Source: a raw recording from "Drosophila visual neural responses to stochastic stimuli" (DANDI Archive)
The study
The authors altered ion channel expression in single cell types of the fly motion-detection circuit and imaged neurons in living flies viewing visual stimuli, to ask how input timing affects the speed tuning of motion detection.

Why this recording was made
It is one of many recordings, not chosen for what it shows, and may be uneventful. It shows the optic lobe of a living female Drosophila with RNAi against the calcium channel cacophony in the inhibitory amacrine cell CT1; controls without RNAi are in the same collection. Two-photon imaging (930 nm) of CT1's lobula terminals; the single grey panel is GCaMP6f fluorescence, brighter when calcium rises. The clip covers 0 to 59.69 s in 195 frames, about 0.31 s apart, each averaging 4 raw frames (raw 1-780 of 11577), so faster changes are blurred. Times assume 13 Hz; the series header says 3 Hz, taken to be an error. Stimuli during the clip and the scale are not stored. Frames appear already motion-corrected (black margins and jumps possible). Smoothing 1 px, fixed contrast, enlarged 2x, no bleaching correction; orientation may be rotated or mirrored. Stripes or uniform flicker are probably stray stimulus light.

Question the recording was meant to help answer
How does calcium in CT1's lobula terminals behave over time during visual stimulation when cacophony is targeted by RNAi?

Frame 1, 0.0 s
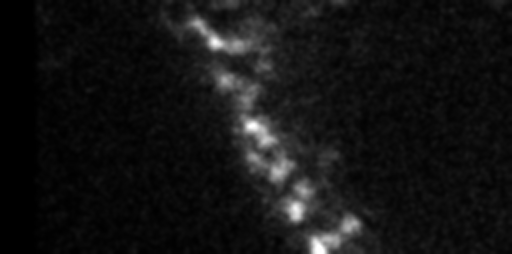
CT1 is a single wide-field amacrine cell per optic lobe, and this frame cuts across its lobula terminals, which form a narrow, beaded band, presumably in layer Lo1. From other work, CT1 places roughly one terminal in each visual column, joined by neurites so thin that neighbouring terminals act as nearly independent electrical compartments. In the lobula, OFF-pathway neurons such as Tm1 and Tm9 excite these terminals when light dims, and CT1 releases GABA onto T5 dendrites, helping them prefer one direction of motion. Cacophony is the pore-forming subunit of the fly's main presynaptic voltage-gated calcium channel. Knocking it down should weaken or reshape calcium entry, and so probably the timing of inhibition onto T5, though RNAi rarely removes a channel completely.

GCaMP6f already marks the terminals above a dark background, as separate knots and short linked segments; some knots may be one column's terminal, others several overlapping. Brightness differs between neighbours, but a single frame cannot separate calcium level from sensor amount, terminal volume or depth in the focal plane. This is therefore a starting level, not evidence of a response; whether terminals brighten together, in turn or hardly at all will show how calcium is handled here.

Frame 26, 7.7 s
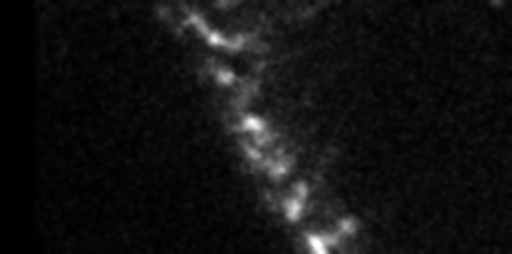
CT1's lobula terminals hold a nearly steady calcium level through most of these first 8 s, with no band-wide rise and no wave passing from one terminal to the next. The band does lose about 8% of its brightness within the first 1.2 s and then levels off, too little and too early to read as a visual response. The same terminals stay brightest throughout. The main exception is the knot beside the brightest mid-band terminal, which fades by about a third by 6.5 s while that neighbour stays bright. A local fall in calcium would fit the electrical isolation of CT1's terminals known from other work. However, nearby knots also change outline and partly merge, so a slight shift of the tissue through the focal plane is at least as likely.

From 4.0 to 6.2 s even the empty tissue brightens evenly, which is probably stray stimulus light rather than calcium. If so, the fly saw about 2 s of brighter display and then a dimming, the change that should excite CT1 through its OFF-pathway inputs, yet the terminals do not rise after it. Weakened calcium entry after cacophony knockdown could give such quiet terminals, but so could a weak stimulus, or transients too brief to survive frame averaging. Without a matched control, the steadiness cannot be credited to the RNAi.

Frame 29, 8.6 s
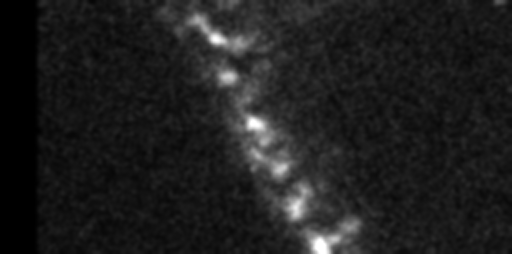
CT1's lobula terminals show at most a slight calcium rise as the display probably brightens again. Between 8.0 and 8.3 s the empty tissue around the band brightens evenly and stays brighter, which fits stray stimulus light like that at 4.0–6.2 s. Allowing for that light, the terminals together end about 6% brighter than at 8.0 s, a change close to the band's own drift over the previous seconds.

If the fly's screen did brighten, a small net effect is not surprising. In other flies, bright bars lower calcium in a CT1 lobula terminal when they fall on the centre of its receptive field but raise it when they fall on the surround (PMC8371135), so light covering both could largely cancel. Dimming, which excites the centre, is the better test of whether cacophony loss blunts the response.

The small side knot at the lower end of the band loses about a quarter of its brightness and becomes more diffuse. Its fading begins before the background rises, and neighbouring terminals change outline without a shared fall, so slight tissue movement through focus is likelier than a light-driven drop in calcium.

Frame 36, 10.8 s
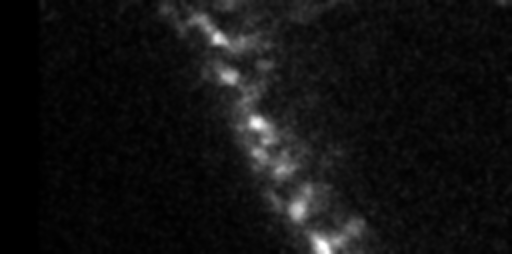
CT1's lobula terminals show no calcium rise as the display probably dims, the change expected to excite them through their OFF-pathway inputs. The empty tissue darkens between 9.8 and 10.5 s and stays dark, reversing the earlier brightening, yet no terminal brightens by 10.8 s. Even allowing for the lost stray light, the band ends about 6% dimmer, undoing the slight rise seen under the brighter screen. That direction is opposite to an OFF response. It could be a small response to light from the receptive-field surround, but a change this size is also within reach of tissue movement.

A strong OFF response should have begun to show in GCaMP6f within these few frames. Its absence fits weakened calcium entry after cacophony knockdown, but the dimming may have been weak or outside these columns' view, and a small or slow response could still be hidden. Without a matched control, the RNAi cannot be credited.

In the lower pair of knots, the upper lobe fades while the lower one stays bright and becomes rounder. Neighbours also change outline back and forth, so tissue movement through focus is likelier than column-specific calcium change.

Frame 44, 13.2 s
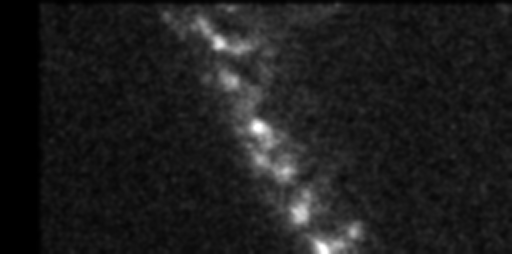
CT1's lobula terminals stay near their earlier calcium level through another apparent display change. The empty tissue remains dark until 12.0 s, brightens evenly by 12.3 s and stays brighter, probably because the screen brightened. The dark phase therefore lasted at least 1.5 s, long enough for a sustained OFF response to accumulate in GCaMP6f, yet the terminals show no shared rise. My earlier reservation about a slow response is now weaker, though a small or brief one could still be missed.

After the brightening calcium does not fall either: once stray light is allowed for, the band is about 3% brighter, too little to separate from movement. Strong light-driven calcium entry is thus not evident for either change. Weakened entry after cacophony knockdown would fit, as would a stimulus that barely drives these columns; only matched controls can separate them.

Individual knots sharpen, blur and merge back and forth, which favours tissue movement over column-specific signalling.

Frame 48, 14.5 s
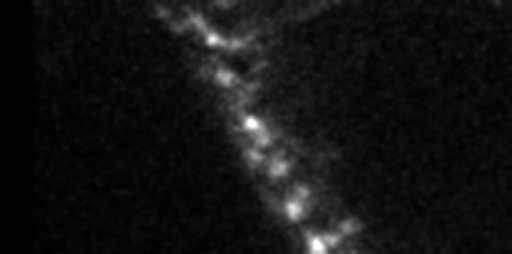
CT1's lobula terminals still give no clear shared calcium response as the display probably dims again. The empty tissue is bright through 13.8 s, intermediate at 14.2 s and fully dark at 14.5 s. One intermediate frame is what averaging over an abrupt change would give, so the light reaching the fly probably fell in a single step, the kind of stimulus that should drive OFF-pathway inputs well.

The terminals keep the same brightness once the lost stray light is allowed for, so no OFF-driven rise has begun. Movement causes larger changes: at 13.5 s several knots blur and merge together, then separate again by 13.8 s, as expected from a brief shift through focus. The darkest phase has only just begun, so later frames are the better test. Weakened calcium entry after cacophony knockdown remains possible, but unproven without a matched control.

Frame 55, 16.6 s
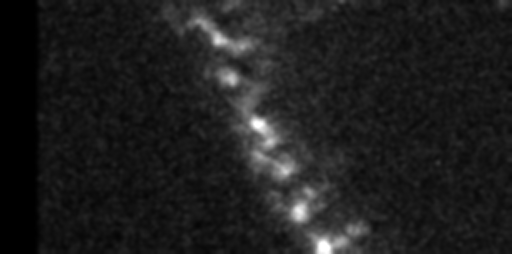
CT1's lobula terminals show no build-up of calcium through a third sustained dark phase, the better test I had been waiting for. The empty tissue stays dark from 14.5 to 16.0 s, yet the brightest mid-band terminal and its neighbours keep much the same level, so an OFF-driven rise that simply needed time now looks less likely. When the background brightens by 16.3 s, the terminals show no fall either; allowing for stray light they end about 3% brighter, within the range of their movement.

Brightenings at about 4.0, 8.1, 12.1 and 16.2 s are evenly spaced, each lasting about 2 s with about 2 s of darkness between, which points to a repeating light–dark stimulus. Repeated quiet makes a missed chance event less likely, but not a stimulus that barely drives these columns. Weakened calcium entry after cacophony knockdown remains one explanation, untested without a matched control.

Knots blur, link and separate again, so tissue movement probably explains their local changes.

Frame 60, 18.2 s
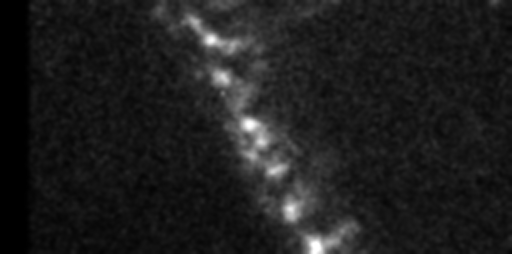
CT1's lobula terminals again hold their calcium nearly steady, here under a screen that probably stays bright throughout. The empty tissue keeps the same raised level from 16.6 to 18.2 s, so these frames test sustained light, not dimming. The brightest mid-band terminal and its neighbours neither fall together nor change in sequence. A sustained fall would be expected if light simply withdrew OFF-pathway drive from the receptive-field centres; either that drive was already low, the surround offset it, or the stimulus did not reach these columns. On the roughly 4 s rhythm a dimming is due next, and that will be the fresh test of OFF excitation.

The linked pair below the mid-band terminal separates by 17.2 s and keeps changing outline, probably through small focus changes. The band's sideways shift at 18.2 s matches that of the image margin, so it mostly reflects frame alignment. Weakened calcium entry after cacophony knockdown remains possible, but cannot be judged without a matched control.

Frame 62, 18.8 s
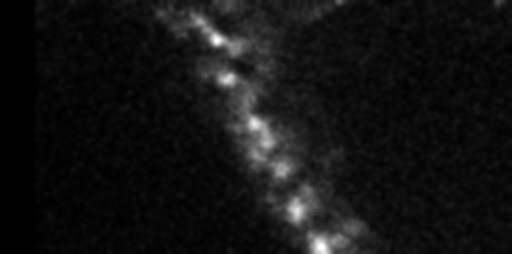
CT1's lobula terminals show no lasting shared calcium rise as the display probably dims for the fourth time. The empty tissue drops from fully bright at 18.2 s to fully dark at 18.5 s, so the period for an OFF-driven response has only just opened. It stays dark at 18.8 s, while the brightest mid-band terminal becomes about a tenth dimmer and its neighbours do not brighten together. The band as a whole keeps its level once stray light is allowed for, so that terminal's dimming need not mean that calcium is falling.

The linked knots below that terminal blur, then rejoin by 18.8 s, and the side branch at the band's lower end breaks into fainter knots. Such mixed changes in outline fit a small shift through focus better than calcium signalling in single columns. A slow response could still follow, and weakened calcium entry after cacophony knockdown remains only one explanation without a matched control.

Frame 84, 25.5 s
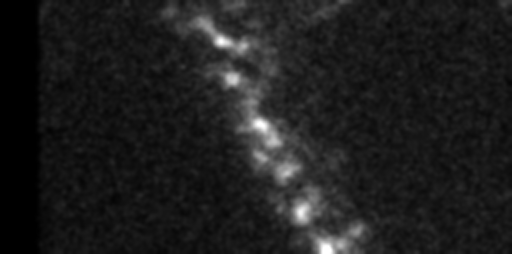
CT1's lobula terminals stay close to their earlier calcium level through the rest of the fourth dark phase and a probable fifth. The empty tissue is dark to 20.0 s, bright from 20.6 to 22.2 s, dark from 22.8 to 24.0 s and bright again from 24.6 s. These changes fit the roughly 4 s cycle, so the display is probably repeating.

The slow OFF-driven rise I had left open does not appear. The band is only some 3–4% brighter at about 21–25 s than in the first half of the clip, and that slight elevation persists through the dark phase and the bright phases on either side, so it drifts instead of following the light. The linked knots below the mid-band terminal separate, blur and change relative brightness in both light and dark phases, so small focus changes remain the likelier cause.

Repeated quiet argues against a large, sustained response to this cycle. Small or brief signals could still be hidden, and weakened entry after cacophony knockdown cannot be distinguished from an ineffective stimulus without matched controls.

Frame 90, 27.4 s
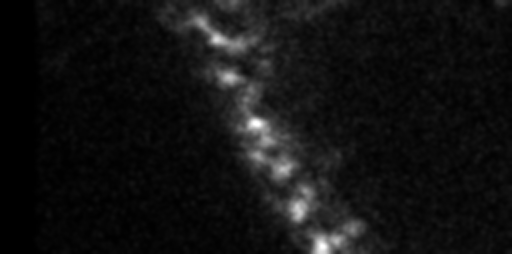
CT1's lobula terminals hold their calcium near the same level through a probable sixth dimming in the roughly 4 s cycle. The empty tissue stays bright to 26.2 s, is partly darker at 26.5 s, and is dark from 26.8 s to 27.4 s. During those first dark frames, when a brisk OFF-driven response should begin to show in GCaMP6f, the brightest mid-band terminal and its neighbours do not brighten together. The band is about 2–3% dimmer after stray light is allowed for, the wrong direction for OFF excitation and small enough to come from movement.

The linked knots below the mid-band terminal change shape and relative brightness from frame to frame without a consistent direction, again pointing to small focus changes rather than signalling in single columns.

This repeat adds to the evidence against a large, cycle-locked response, though a slower rise could still follow. Weakened calcium entry after cacophony knockdown and a stimulus that barely drives these columns remain equally open without a matched control.

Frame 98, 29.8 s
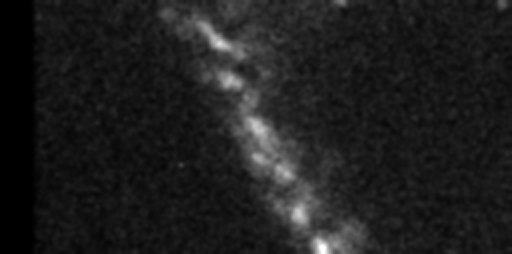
CT1's lobula terminals give no slow calcium rise through the rest of the sixth dark phase: the empty tissue stays dark to 28.3 s, and the mid-band terminal and its neighbours hold their levels. The delayed response I left open therefore does not appear. The background brightens from 28.6 s, again on the roughly 4 s cycle.

By 29.8 s the mid-band terminal has lost its bright core and merges into a fainter streak, despite added stray light. The lower pair's upper lobe and the side branch at the band's lower end also fade, starting by 29.5 s. A light-driven fall in calcium is possible, since less OFF input should reduce calcium entry. However, the band's total signal, with stray light allowed for, hardly changes while these knots spread out, and the fading comes about a second after the brightening, so movement through focus or within the averaged frame is likelier. If the cores return during the same bright phase, that would support movement. Without a matched control, none of this can be assigned to cacophony loss.

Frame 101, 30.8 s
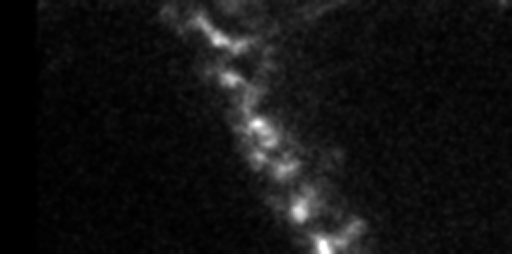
CT1's mid-band terminal regains its bright core by 30.2 s while the empty tissue is still bright. This is the test I set at 29.8 s, and it favours a brief shift through focus over a light-driven fall in calcium. The knots below separate again and the side branch at the band's lower end sharpens in the same frame. Tissue returning to focus would restore outlines as well as brightness in this way, whereas renewed calcium entry should mainly brighten the existing shapes. A calcium change unrelated to the display's brightness cannot be fully excluded.

By 30.8 s the empty tissue has darkened, so a seventh probable dimming has begun on the roughly 4 s cycle. The terminals do not brighten together, but this is only the first dark frame, too early to judge an OFF-driven response. The effect of cacophony knockdown therefore remains unresolved.

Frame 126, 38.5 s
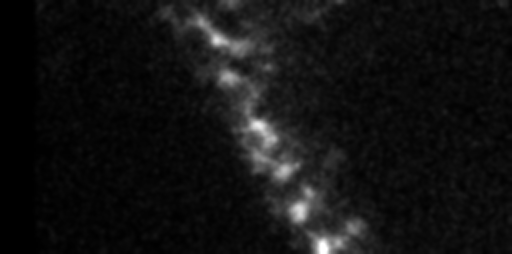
CT1's lobula terminals keep a steady calcium level for nearly eight more seconds, with neither a shared rise nor a lasting decline, and this time the screen probably stays dark throughout. The empty tissue remains at its lowest level from 30.8 to 38.5 s, so the 4 s light–dark cycle has stopped. The terminals therefore have almost 8 s of uninterrupted dimness in which to build up an OFF-driven response, and none appears. This is the strongest evidence so far against a slow response to this dimming, though not against brief transients.

Such a flat level means that calcium entry and removal are probably close to balanced in each terminal. Residual cacophony or other calcium routes could sustain that entry, but brightness alone does not give the resting concentration.

The mid-band terminal keeps its core except for a momentary loss at 36.3 s, when the whole band is displaced and the total signal does not fall. The lower pair's upper lobe and the side branch alternately blur and sharpen, again suggesting tissue movement. Without a matched control, this stability cannot be assigned to the knockdown.

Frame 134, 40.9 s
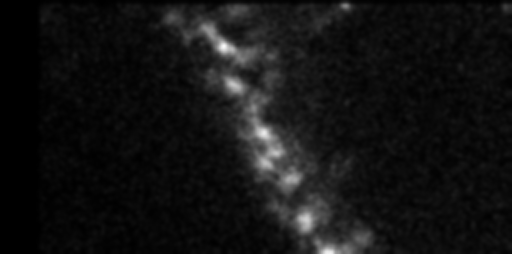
CT1's lobula terminals again hold their calcium nearly steady under a screen that probably stays almost uniformly dark. The empty tissue brightens only faintly from 38.8 s, peaks at about 40.3 s and is fading by 40.9 s. This is slow and about a seventh of the earlier steps, so the light–dark cycle has not resumed and no strong drive to OFF-pathway inputs is evident. The terminals do not rise or fall with it, together or in sequence.

The lower pair's upper lobe fades by 39.7 s, returns by 40.0 s and blurs again at 40.9 s. The side branch at the band's lower end dims in the same two frames, both of which also displace the whole band. Tissue moving repeatedly between two positions, or being smeared within a frame, explains this better than calcium entering single columns. The side knot below the mid-band terminal becomes more compact, probably for the same reason, though a small local calcium rise cannot be excluded.

Cacophony's contribution remains unresolved without a matched control.

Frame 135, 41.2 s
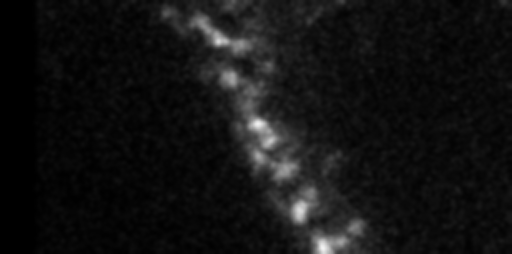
CT1's terminals show no shared calcium change across this single 0.3 s step. The mid-band terminal keeps its bright core, and no neighbours brighten or dim together. The upper lobe of the lower pair reappears beside its bright partner while the side branch at the band's lower end sharpens. Recovery of outlines in both places at once continues the back-and-forth of the previous seconds and fits tissue returning to its earlier position better than calcium entering separate columns.

The side knot below the mid-band terminal becomes fainter, so the small local calcium rise I could not exclude at 40.9 s was not sustained, if it occurred at all. Across this clip's second half that knot tends to brighten when the band is displaced and the side branch to dim, which is how movement, not column signalling, would link them.

One step adds little about cacophony's contribution.

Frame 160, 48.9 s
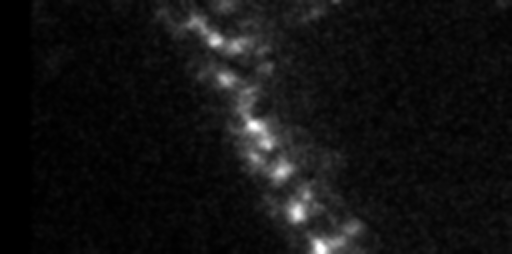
CT1's lobula terminals end these nearly eight seconds close to the calcium level at which they began, with no rise shared along the band and no lasting decline. The mid-band terminal loses its compact core at 43.7 s and again at 46.5 s, when it and the knots below run together into a streak. By 47.7 s the knots have separated and the core is bright again. Outlines and brightness recover together, as at 30.2 s, and the band's total signal stays level at both fadings, which fits moving tissue better than calcium leaving and re-entering terminals.

The empty tissue stays near its dark level apart from faint, slow changes, so the regular light–dark cycle is still absent and these fadings cannot be tied to light steps. The whole band now jerks about every 1.4 s, a rhythm the terminals' changes of outline partly share; brain movement in the living fly, perhaps from muscle contractions, is a reasonable guess. The lower pair's upper lobe shrinks to a faint point by 48.9 s while its partner stays bright, probably for the same reason.

Brief transients could still be blurred by frame averaging, and the part played by cacophony loss remains unresolved without a matched control.

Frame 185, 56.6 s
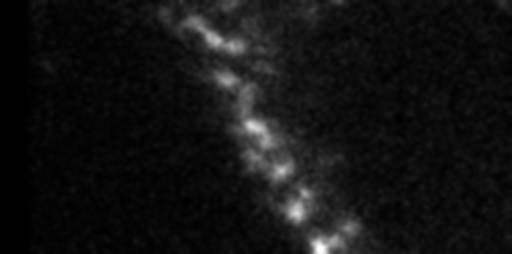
CT1's lobula terminals keep their calcium near the same level for almost eight more seconds, with no shared rise, no sequence from column to column and no clear lasting decline. The screen probably stays dark: the empty tissue shows only two faint, slow brightenings, near 53 and 55 s, and the terminals do not follow them. These seconds therefore describe resting calcium in near-darkness, not a response to light steps.

The mid-band terminal loses its bright core at 49.5 and 54.8 s, when the band is displaced furthest, and recovers it within about 0.6 s each time. At 56.6 s it again stretches into a streak with the knot below, just as the knots at the band's upper end run together. At 49.5 and 54.8 s the band's total signal does not fall. A drop in calcium should dim these terminals without merging their outlines, so movement through focus or during frame averaging is likelier. The lower pair's upper lobe broadens from 50.2 s and is a small point again at 56.6 s, another reversible change of outline.

Residual cacophony or other calcium routes may maintain this level, but the knockdown's effect cannot be judged without a matched control.

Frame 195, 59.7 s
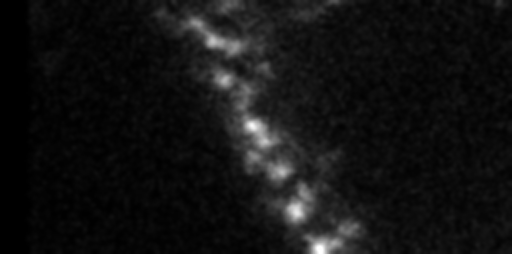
CT1's lobula terminals finish the minute only slightly below the calcium signal they showed early on, with no shared rise and no spread between columns in these last 3 s. The band ends about 10% below its first second but within a few per cent of its level from 1.2 s onward. The side branch at the band's lower end, however, stays about a third fainter than in the first 7 s; slow drift through focus could cause this, as could a lasting local fall in calcium. At 57.5 and 59.1 s the mid-band terminal runs into the knot below while that branch fades further. By 58.2 s, and again by 59.7 s, the knots and branch are more distinct, and such linked, quickly reversed changes again fit tissue movement.

Across the clip, the terminals show no large response to the light–dark cycle that ran from 4.0 to 30.8 s, nor to the near-darkness that followed, while a persistent signal marks them throughout. Weakened cacophony-dependent entry could contribute, with residual channels or other routes balancing calcium removal. But other flies with the same knockdown show band-wide rises of more than 80% in their recordings, so the knockdown does not by itself make these terminals silent. A stimulus that barely drives these columns, this fly's own state, or transients lost to averaging are all possible.

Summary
CT1 is a single wide-field amacrine cell whose lobula terminals, from other work, sit roughly one per column (PMC6338461) and act nearly independently. OFF-pathway neurons such as Tm1 and Tm9 excite them, and calcium entry, probably partly through cacophony, drives GABA release onto T5.

Here the terminals kept a nearly steady GCaMP6f level for 59.7 s. The empty tissue brightened seven times between 4.0 and 30.8 s, about 2 s bright and 2 s dark, probably stray light from a repeating display; it then stayed dark apart from faint, slow changes. The terminals showed no OFF-driven rise in any dark phase (such as 10.5–12.0, 14.5–16.0 and 26.8–28.3 s) or in the long darkness after 30.8 s, and no spread from column to column. With stray light subtracted they were about 2% brighter in bright phases, opposite to an OFF response. The band lost about 8% in the first 1.2 s, and one side branch near its lower end dimmed by about a third, mostly between 7 and 11 s, and stayed dim. The mid-band terminal lost its compact core at 29.8, 36.3, 43.7, 46.5, 49.5 and 54.8 s while the band's total signal held level, so movement is likelier than calcium leaving the terminal.

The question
The movie answers the question partly. With cacophony targeted by RNAi, calcium in these terminals looks steady through seven light–dark cycles and nearly 30 s of near-darkness, without a large response shared along the band. A shared cycle-locked change of 10% would have been clear. Smaller, brief or single-column signals could be hidden, and what these columns saw is unknown. The movie cannot show that knockdown caused the quiet. Three other flies with the same RNAi show band-wide rises of about 84–90% in their recordings, and one control clip is as flat as this one (about 10% range); stimuli are unknown in all of them. Quiet terminals are therefore neither required by the knockdown nor peculiar to it. Controls matched for stimulus are needed.

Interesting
1. Terminals differ in brightness, and their ranking largely persists, apart from the dimmed side branch. Columns may differ in resting calcium, or only in sensor amount, volume or depth. I am confident of the pattern but not its cause. Co-expressing a calcium-insensitive red marker and imaging in three dimensions would help separate these.

2. The terminals do not show an OFF response to the 4 s cycle, and may gain about 2% in light. In other flies, bright bars on a CT1 terminal's surround raise its calcium while those on its centre lower it (PMC8371135), so whole-field light could largely cancel. I am fairly sure no large response occurs, but the 2% is weak, was absent in the last two cycles and could come from movement. Recorded stimulus times, small dark bars and matched controls would test this.

3. Separate knots blur or fade together and recover within about a second (29.8–30.2 and 54.8–55.1 s). In the second half the band jerks about every 1.4 s, and with each jerk some knots tend to dim as others brighten. Brain movement, perhaps from the fly's muscles, is likely; synchronous calcium change is less so. A red structural marker and simultaneous behaviour video could distinguish them.

